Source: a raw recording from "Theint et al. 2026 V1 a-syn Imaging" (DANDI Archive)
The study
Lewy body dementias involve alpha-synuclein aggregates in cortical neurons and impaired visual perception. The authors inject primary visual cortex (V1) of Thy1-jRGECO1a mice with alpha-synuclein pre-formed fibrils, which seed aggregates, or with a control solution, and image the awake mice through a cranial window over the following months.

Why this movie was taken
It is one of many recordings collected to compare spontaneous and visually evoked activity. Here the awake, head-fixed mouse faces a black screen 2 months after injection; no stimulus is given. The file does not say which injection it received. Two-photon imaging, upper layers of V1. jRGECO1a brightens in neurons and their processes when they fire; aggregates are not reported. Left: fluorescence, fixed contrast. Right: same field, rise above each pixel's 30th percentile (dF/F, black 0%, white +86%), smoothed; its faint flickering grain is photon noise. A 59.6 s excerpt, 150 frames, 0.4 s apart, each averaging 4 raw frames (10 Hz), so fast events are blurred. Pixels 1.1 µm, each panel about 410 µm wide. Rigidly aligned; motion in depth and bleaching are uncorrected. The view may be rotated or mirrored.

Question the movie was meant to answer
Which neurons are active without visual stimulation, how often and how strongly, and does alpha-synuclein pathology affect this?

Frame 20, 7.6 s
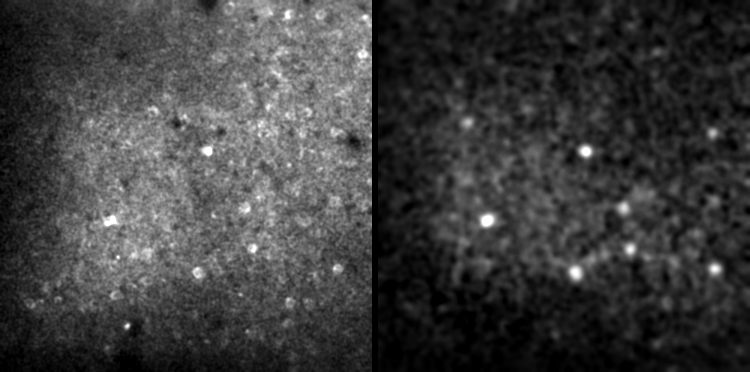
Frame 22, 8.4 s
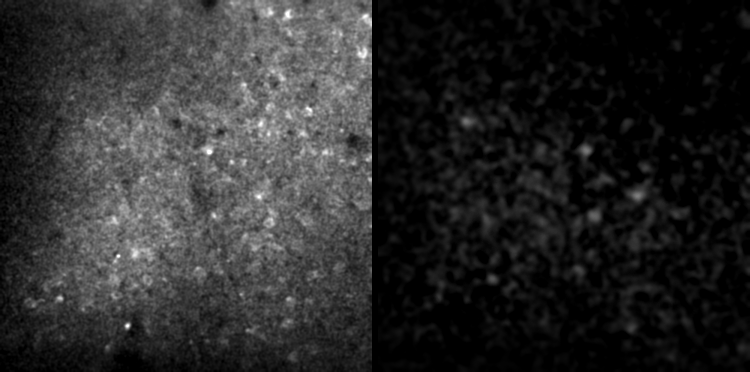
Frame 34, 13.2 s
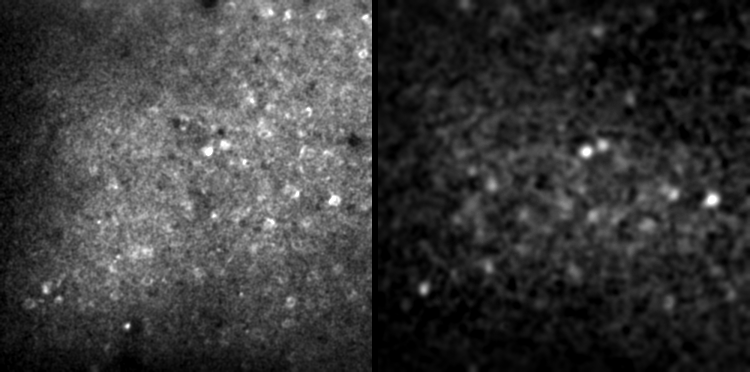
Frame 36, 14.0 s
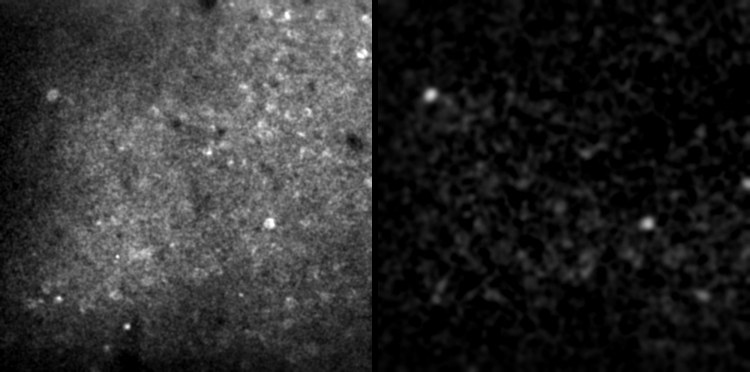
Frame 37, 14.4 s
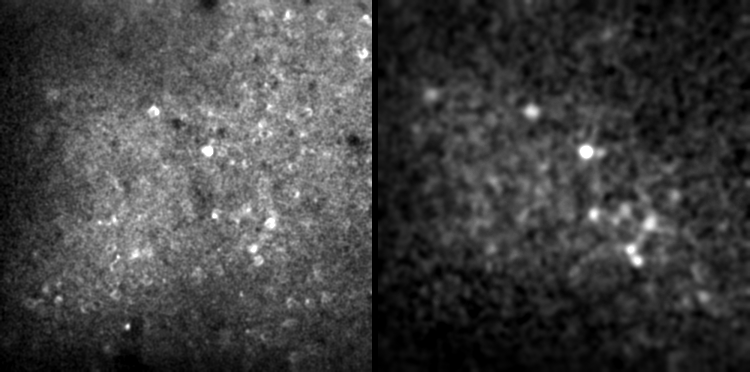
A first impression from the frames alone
A second recurring participant that the notes never tracked as one cell. Comparing positions across the close-ups, what appears to be the same soma is clearly active at 7.6, 14.4, 21.2, 44.0, 54.4, 57.6 and 59.6 s, with faint signal at 3.2, 14.8 and 40.8 s. It therefore joins about five of the ten shared events and leads the final rise. The central neuron is absent or weak in several of these (21.2, 54.4, 59.6 s). The notes describe these firings as separate cells, so the summary's single-hub picture may be incomplete. More than one strongly coupled cell, each linked to a different subset of events, is an inference.

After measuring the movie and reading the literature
One busy neuron that often joins shared events
One very active nerve cell in a resting mouse's visual cortex takes part in about half of the moments when many cells fire together, more than random timing predicts, but whether this goes beyond what its high firing rate explains depends on how firing is counted.

The test that would settle this, deconvolution of the full 300 s at 10 Hz, could not be run: only 60 s, averaged to 0.4 s frames, is available.

The first reader's observation is right. One soma produces every firing listed, with its peak within about three pixels in 13 of 13 frames. The only close neighbour seen, about 15 µm away, is plainly separate at 14.4 s. Transients reach 0.5 to 0.9 dF/F after full neuropil subtraction. The reader missed strong firing at 3.6, 12.8 and 20.8 s.

With 11 abrupt rises in a minute the cell ties for the most active of 205 spots; the median is three. It joins five of nine population events, against 1.9 if its own trace is slid in time (p 0.007). That excess holds in 12 of 12 rise-based settings, less firmly with a state-based score. About 20% of all cells also pass.

Is it more than a busy neuron? The answer depends on how rises are counted. In 8 of 12 settings its participation, given its rate, is between the 67th and 90th percentile; in the other four, at stricter thresholds, it is at the 99th or above. I favour the strong end of a continuum, but an exceptional cell is not excluded. At the first threshold two cells join six events and six, including this one, join five, so the single-hub summary is too simple.

The further idea, that two hubs serve different events, is not supported. This cell and the central one coincide five times against 1.9 expected, more than 90% of active pairs. Nor does it lead: among six joined events it is early in two, simultaneous in three and late in one. The final rise is cut off by the end of the clip.

Processing: averaging and one optical plane cannot invent the firing, but they blur order within 0.4 s, can inflate coincidence, and could hide cells stacked in depth. The excerpt limits the event count to about ten. Out-of-focus light imitates coupling: cell-free spots correlate with the population as well as cells do, so trace correlation was set aside.

A soma at the matching place a month earlier joins four of nine events, and all four other movies contain a few frequent participants. The nearest paper opened, PMC6557841, already describes graded coupling in mouse V1. The source preprint could not be opened. What drives the events, and any link to alpha-synuclein, is untested.

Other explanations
1. A truly exceptional participant beyond its rate: supported in 4 of 12 settings, not in 8 of 12. Needs the full 300 s at 10 Hz. About 20%.
2. A second hub tied to a DIFFERENT subset of events from the central neuron: against. Their rises coincide within 0.4 s 5 times (chance 1.9, p 0.007), partial correlation +0.15, p 0.035. Their overlap, 5 of 9, is at the 90th percentile of 272 active pairs, though only the 77th of pairs that include the central cell. For: incomplete overlap (16.4 and 35.6 s central only; 21.2, 43.6 and 59.6 s this cell only). About 5%.
3. A leader that triggers events: of the 6 joined among the ten largest, it rises one frame early in 2, together in 3 and one frame late in 1. Cross-correlation peaks at zero lag; lead index 71st percentile. About 3%.
4. Merged abutting somata: against, peaks within about 3 px and the close neighbour is resolved. Cells stacked in depth cannot be excluded in one plane. About 4%.
5. Artefact: against for the firing, 0.5-0.9 dF/F after full subtraction. Trace correlation with the population is unreliable: blank spots give the same median r, 0.26, and 81% pass the shift test. About 1%.
6. Alpha-synuclein effect: untestable, injection not stated. About 2%.

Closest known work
Nearest: PMC6557841 (passages opened): mouse V1 layer 2/3, two-photon calcium, spontaneous activity; pyramidal cells form a broad continuum from weakly coupled soloists to strongly coupled choristers. Same: graded coupling with several coupled cells. Differs: GCaMP6s, pairwise correlation, no alpha-synuclein. What is left as new: only this individual cell and its likely recurrence a month apart.
PMC8376248 (passages opened): awake mouse V1 layer 2/3 followed for weeks; <20% of neurons belong to more than one stable ensemble and >60% of a stable ensemble's neurons stay active. Same: persistence and shared membership. Differs: ensemble analysis of many cells.
PMC13171287 (passages opened): population coupling in macaque V1/V4, citing Okun 2015.
PMC4492006 (passages opened): awake rat cortical firing groups into avalanches.
PMC8643497 (passages opened): fibril-seeded mice, somatosensory cortex, higher spontaneous activity, no correlation difference in stationary epochs.
PMC6458908 and PMC6450901: seen in search only.

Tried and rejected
My first submitted reading, 'participation ordinary for its rate', rested on one threshold and is narrowed after a check. The first central-neuron trace and the ROI in a check were off centre; redone at (207,150). Trace correlation with the population mean was rejected because cell-free spots score as high. The event-time control is only partly clean: 49% of cell-free spots had at least one rise and 51% of their rises fall in event windows, against 41% for cells, although only 10 of 150 blank spots joined two events and none more. Registration to the 3-month grating movie and to mouse 328 gave peaks of 7.2 and 6.4, against 30.6 for the 1-month movie, so neither was used to match cells. At 1 month the central cell was not convincingly in plane: its marked position scored 0 of 9 events, and the nearest active spot lies about 3 px away. Not run: deconvolution of the full 300 s at 10 Hz, which was not available.

